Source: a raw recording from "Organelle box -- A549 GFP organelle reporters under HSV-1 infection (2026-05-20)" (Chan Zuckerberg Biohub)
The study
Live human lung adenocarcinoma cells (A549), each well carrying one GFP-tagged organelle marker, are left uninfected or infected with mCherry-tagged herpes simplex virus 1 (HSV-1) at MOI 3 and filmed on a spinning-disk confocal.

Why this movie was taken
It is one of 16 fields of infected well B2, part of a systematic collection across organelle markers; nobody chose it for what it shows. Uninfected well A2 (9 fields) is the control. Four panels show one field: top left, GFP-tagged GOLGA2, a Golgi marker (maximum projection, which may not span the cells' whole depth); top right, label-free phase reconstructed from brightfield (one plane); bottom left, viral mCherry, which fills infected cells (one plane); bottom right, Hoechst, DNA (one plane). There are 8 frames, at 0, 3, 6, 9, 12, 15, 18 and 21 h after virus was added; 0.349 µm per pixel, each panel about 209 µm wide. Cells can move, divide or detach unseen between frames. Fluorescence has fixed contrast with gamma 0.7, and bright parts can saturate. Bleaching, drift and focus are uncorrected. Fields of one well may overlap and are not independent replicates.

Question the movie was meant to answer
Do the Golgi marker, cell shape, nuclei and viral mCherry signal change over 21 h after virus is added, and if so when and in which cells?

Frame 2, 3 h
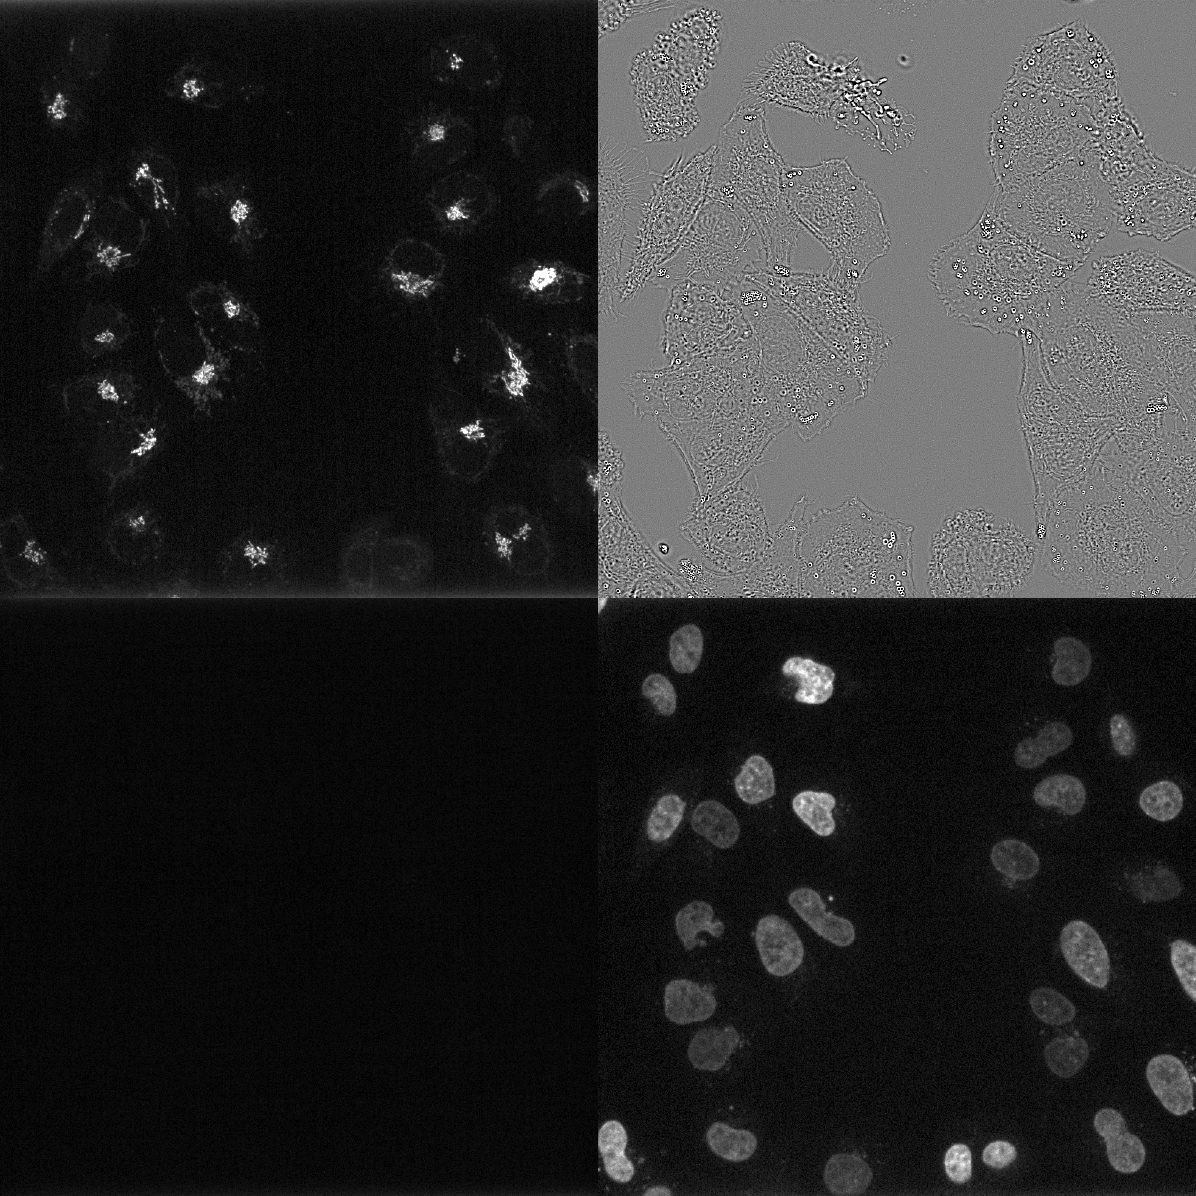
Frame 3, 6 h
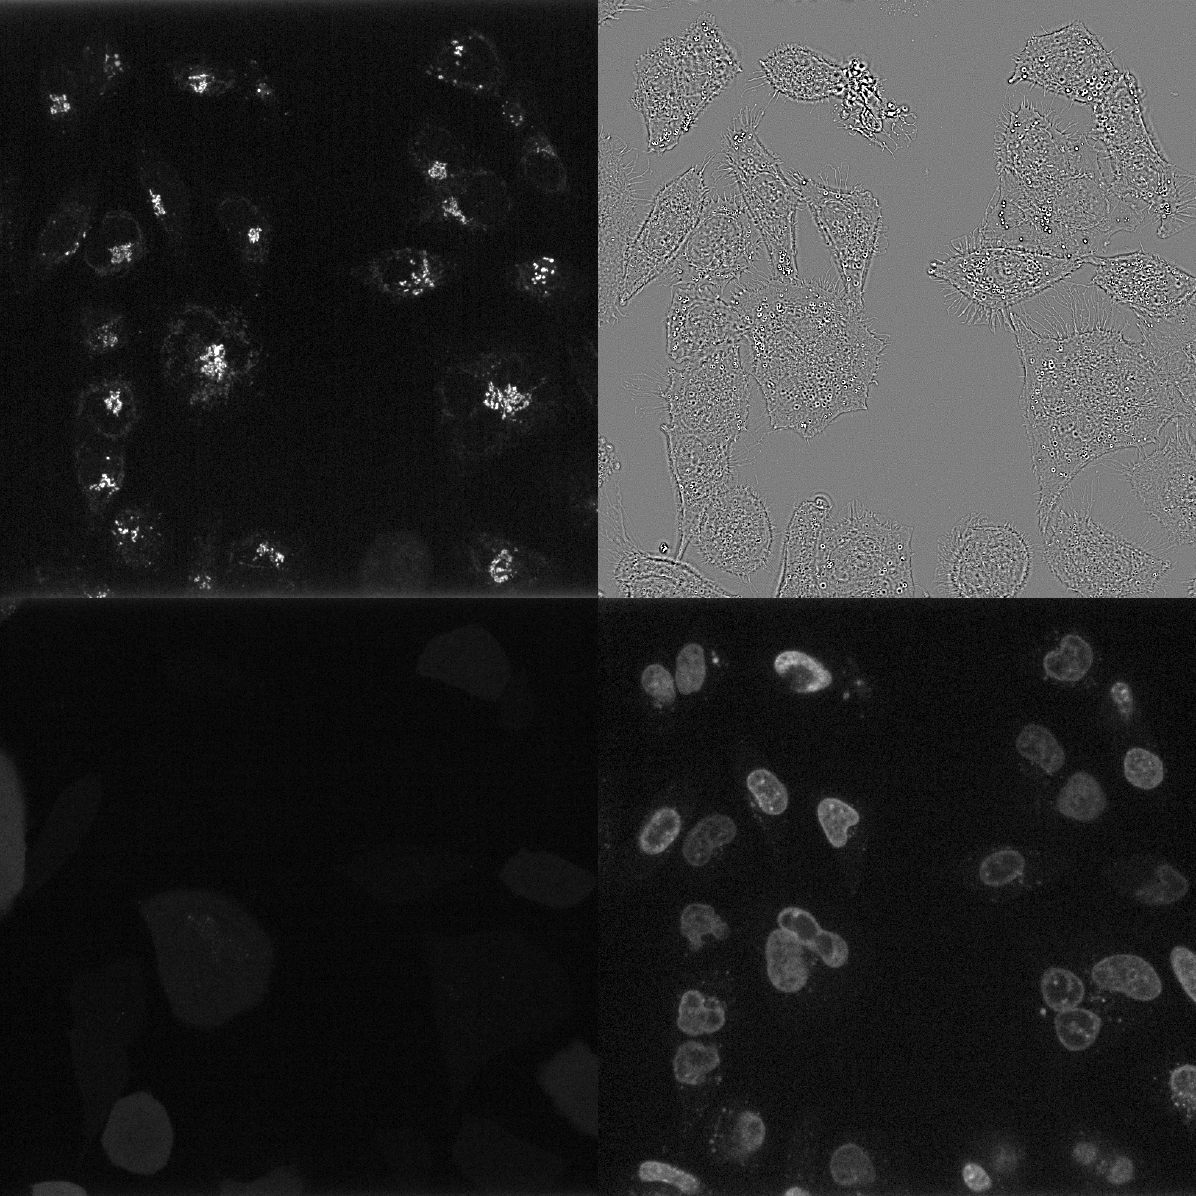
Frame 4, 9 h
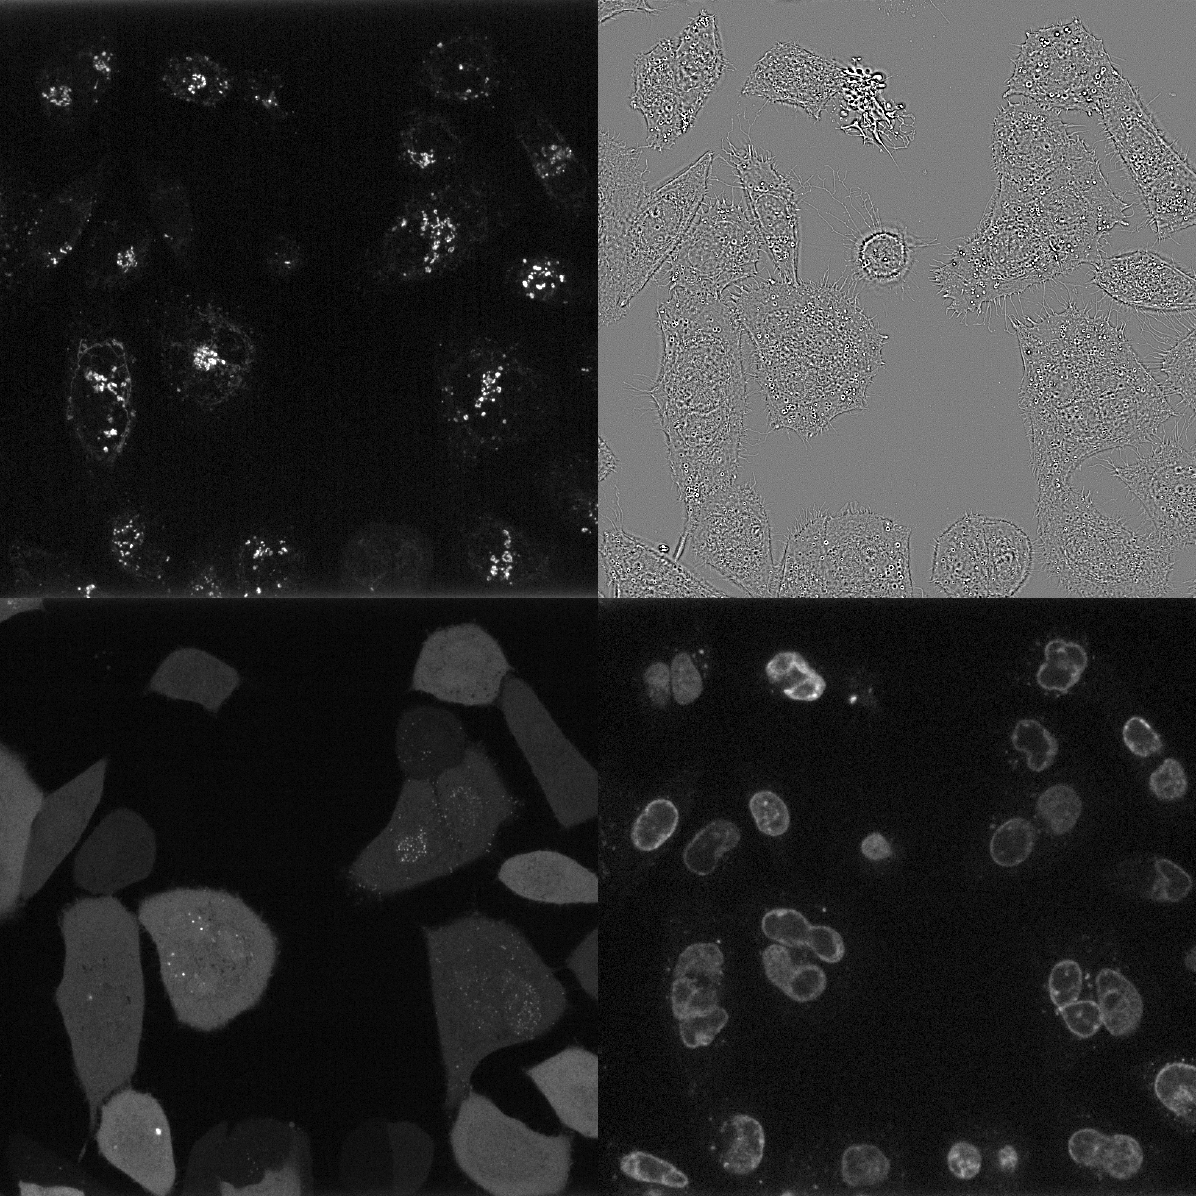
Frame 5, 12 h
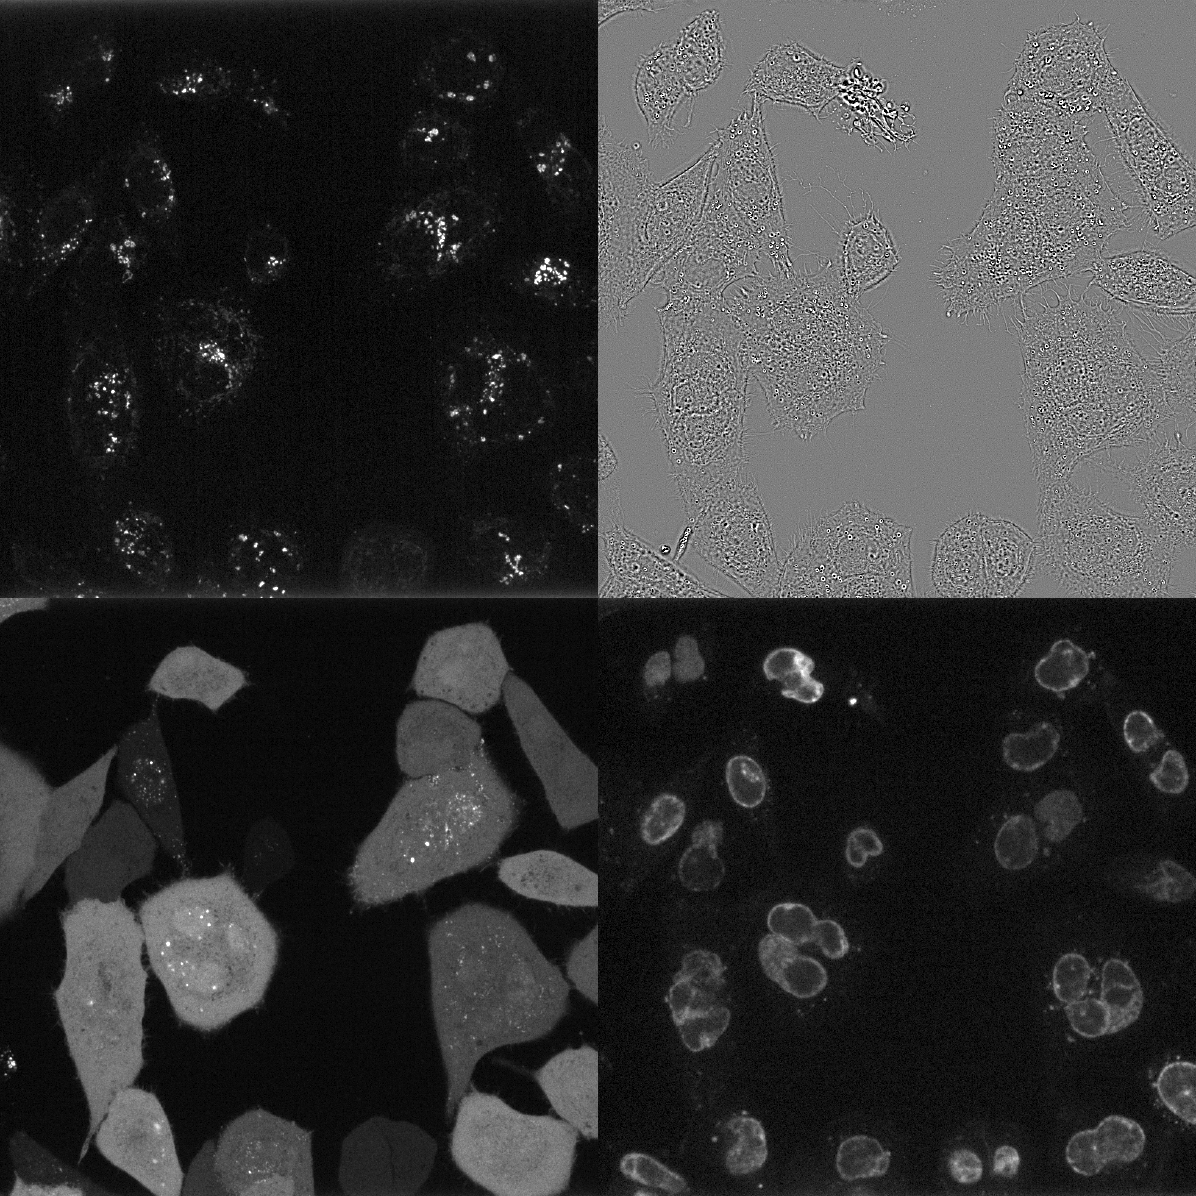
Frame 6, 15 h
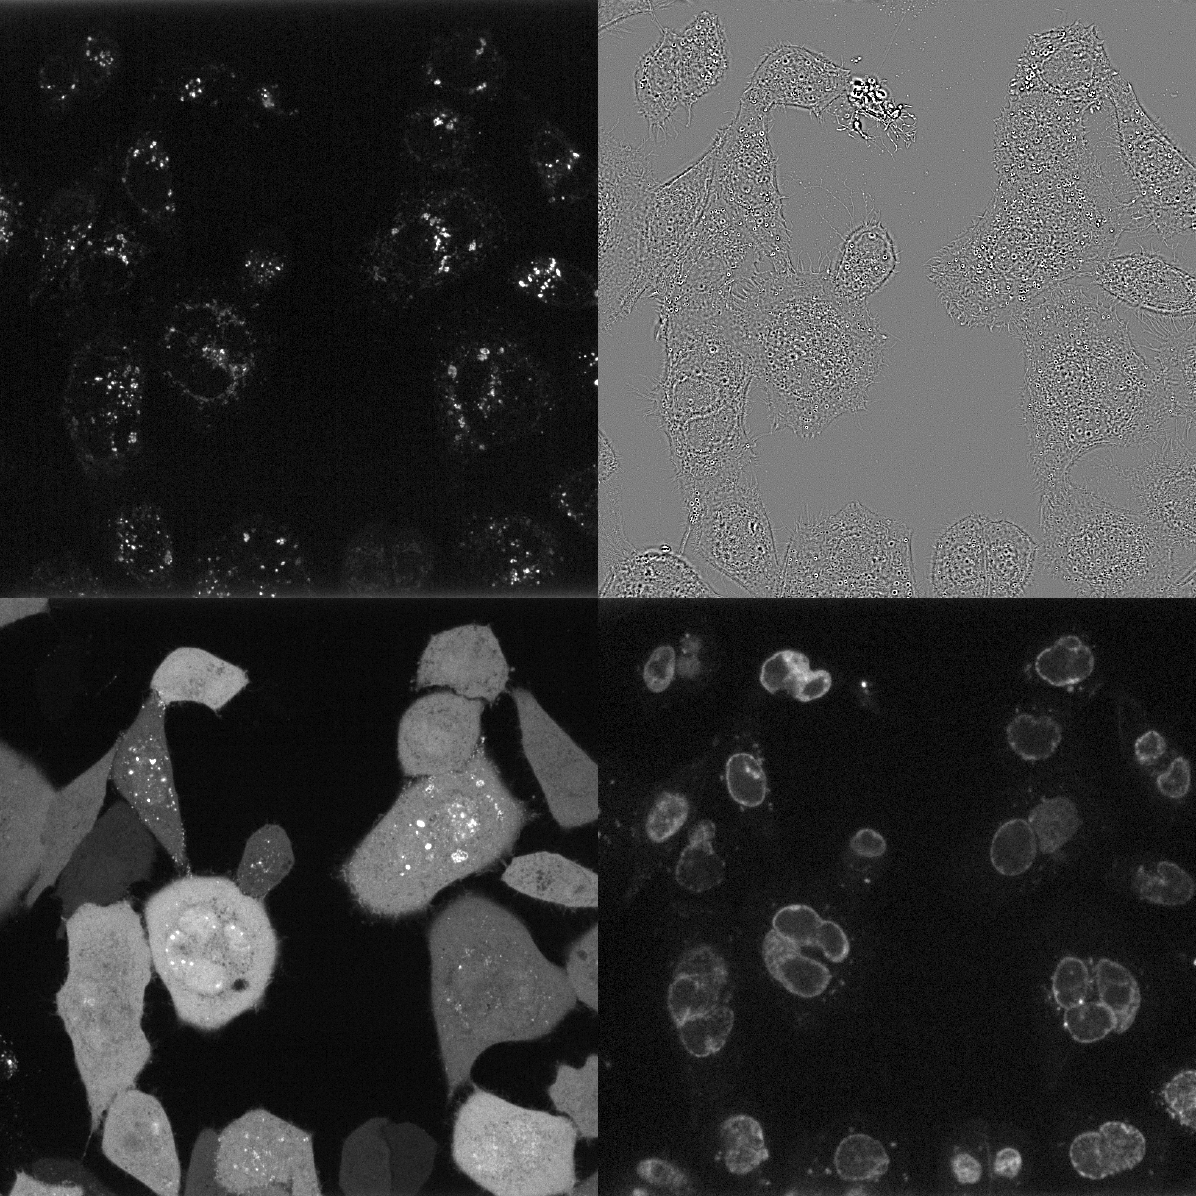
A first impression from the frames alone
Infected neighbours appear to fuse, drawing nuclei together and pooling their Golgi into one large cluster before it scatters. Seen: nuclei that were apart at 3 h sit together at 6 h beside one large GOLGA2 cluster, in a single mCherry-filled outline. In the lower right island, a boundary present at 9 h is gone at 12 h and mCherry is continuous across it. The left multinucleate cell keeps its pooled cluster at 9 h, when GOLGA2 is already punctate in other cells. Inference: microtubule and dynein transport is still working early enough to gather several Golgi and nuclei, so ribbon breakup is not simply loss of that transport. Most HSV-1 strains do not readily form syncytia, so fusion as early as 6 h is worth checking. Overlapping cells, or cells already binucleate (likely in part for the right trinucleate cell), remain alternatives.

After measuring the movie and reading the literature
Three herpes-infected cell groups appear to fuse
In one field of herpes-infected lung cancer cells, three of four flagged cell groups lost a visible boundary between 3 and 9 hours, and in two of them two separate Golgi bodies became one cluster that later scattered.

The tests that would prove fusion (membrane dye, cytoplasmic mixing, blocking viral glycoproteins) and transport (microtubule marker or inhibitor) cannot be run on these data. What can be said is that in 3 of 4 named cell groups a boundary visible in phase disappears, and in 2 of 4 two compact Golgi become one.

In the left island a phase line separates two nuclei at 3 h, each with a GOLGA2 cluster, 26 µm apart. At 6 h the line is gone, one mCherry outline holds all the nuclei and one cluster remains. It is compact at 9 h and loosens from 12 h. In the right trinucleate cell one mononucleate cell joins a pair of nuclei already sharing a Golgi; two clusters become one and a phase line is lost, with a third of the GFP signal missing, and the pool is granular by 9 h.

A third group gives the clearest boundary loss: a sharp line with one Golgi on each side at 6 h is absent at 9 h, and a thin mCherry seam left at 9 h is gone from 12 h. Its Golgi are granular when they meet. The left-column cell never pools its Golgi.

Several results weigh against a broad claim. Similar mCherry is not diagnostic: an adjacent cell that keeps its edge reaches the same level by 15-18 h. A seam filter did not distinguish fused from unfused pairs. Apparent continuity in B2_6 was reversed later. My first screen could not have detected dimmer mergers; rerun without a brightness floor, it shows no convincing two-cell merger in three other infected fields (29 cluster pairs at 3-6 h) or two controls (23 pairs), against two in this field (13 pairs). This field was chosen because of those events, so no rate follows. One uninfected cell gathers two Golgi groups into one, so Golgi gathering alone shows neither fusion nor infection.

Maximum projection could exaggerate compactness but not the lateral convergence; the 3 h gap hides the path.

Fusion is still the best explanation (inference), most simply by viral glycoproteins. Directed transport is about even odds; contraction is a live rival. The nearest paper opened shows HSV-1 syncytia in Vero at MOI up to 3 only with a drug; small HSV syncytia and Golgi dispersal with microtubule disruption are published. What is left as new is the live order of boundary loss, pooling and scatter in two cells. Ten abstract searches found no such report, which is weak evidence of absence.

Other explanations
(a) Already multinucleate, or failed division: true for the pair inside the trinucleate cell; control A2_8 shows a binucleate cell dividing into clustered nuclei, and control A2_2 a single cell merging two Golgi groups. Against it: a phase boundary and separate nuclei first, and no mitotic figure seen. About 7%.
(b) Overlapping or tightly pressed cells: a real trap. B2_6 pairs that look continuous at 6 or 12 h show a step later. Against it here: the outline stays seamless for 9 h or more and the phase line vanishes. About 12%; a focal-plane change hiding the phase line is included.
(c) Similar mCherry by chance: equal levels do occur between cells that keep an edge, so levels alone prove nothing; the lost edge is the evidence.
(d) Golgi brought together by cell rounding or contraction rather than directed transport: not excluded, about 40%.
(e) Projection: GFP is a maximum projection, so two Golgi at different heights could look joined. Unlikely as sole cause because clusters moved 24-26 µm laterally into one; it could exaggerate compactness.

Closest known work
Nearest opened: PMC5962101 (in part): HSV-1 KOS and 17 at MOI up to 3 in Vero form syncytia with salubrinal, and only treated cells did; scored at 12-18 h. Same: HSV-1 fusion within hours at MOI 3. Differs: drug, Vero, fixed or flow endpoints, no Golgi in passages read. 
PMC8537622 (review, in part): HSV syncytia often hold no more than 10 nuclei, with strain variation. No Golgi dynamics in passages read. 
PMC9262197 (in part): Golgi dispersal and microtubule disruption in HSV-1-infected U2OS; no fusion in passages read. 
PMC2882321 (in part): ICP0 dismantles microtubules in HSV-1-infected Vero; it cites Avitabile 1995 on microtubule and Golgi redistribution (not opened). 
PMC6713163 (in part): Golgi ribbon fragments in multinucleate muscle, an opposite outcome. 
PMC10892784 (abstract only): hyperfusogenic gB of strain ANG. 
From memory, not retrieved: Ho et al. 1990, Golgi movement in fused mammalian cells. 
Left as new: only the live order, boundary loss then pooled Golgi then scatter, in two HSV-1-infected cells.

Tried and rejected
First merger screen: rejected as evidence of absence, because its brightness floor excluded the other infected fields; replaced by checks. Nuclear neighbour fractions and Golgi counts per nucleus: no infection-specific rise at 3-6 h; nuclear splitting is unreliable once Hoechst becomes rim-like. Seam filter: did not separate fused from unfused pairs. First GFP box for the trinucleate cell missed the pair's Golgi; redone in a check. GFP conservation as proof of pooling: rejected (293k to 343k in one, 544k to 366k in the other, and 404k at 0 h). B2_15 elongated cell brightening 30 to 217 at 12-15 h: not fusion, it overtakes its neighbour (693/419 at 18 h). B2_6 lower pair, continuous at 12 h, step at 15 h; B2_6 upper pair, mingled Golgi at 6 h, mCherry step at 9 h: both rejected.

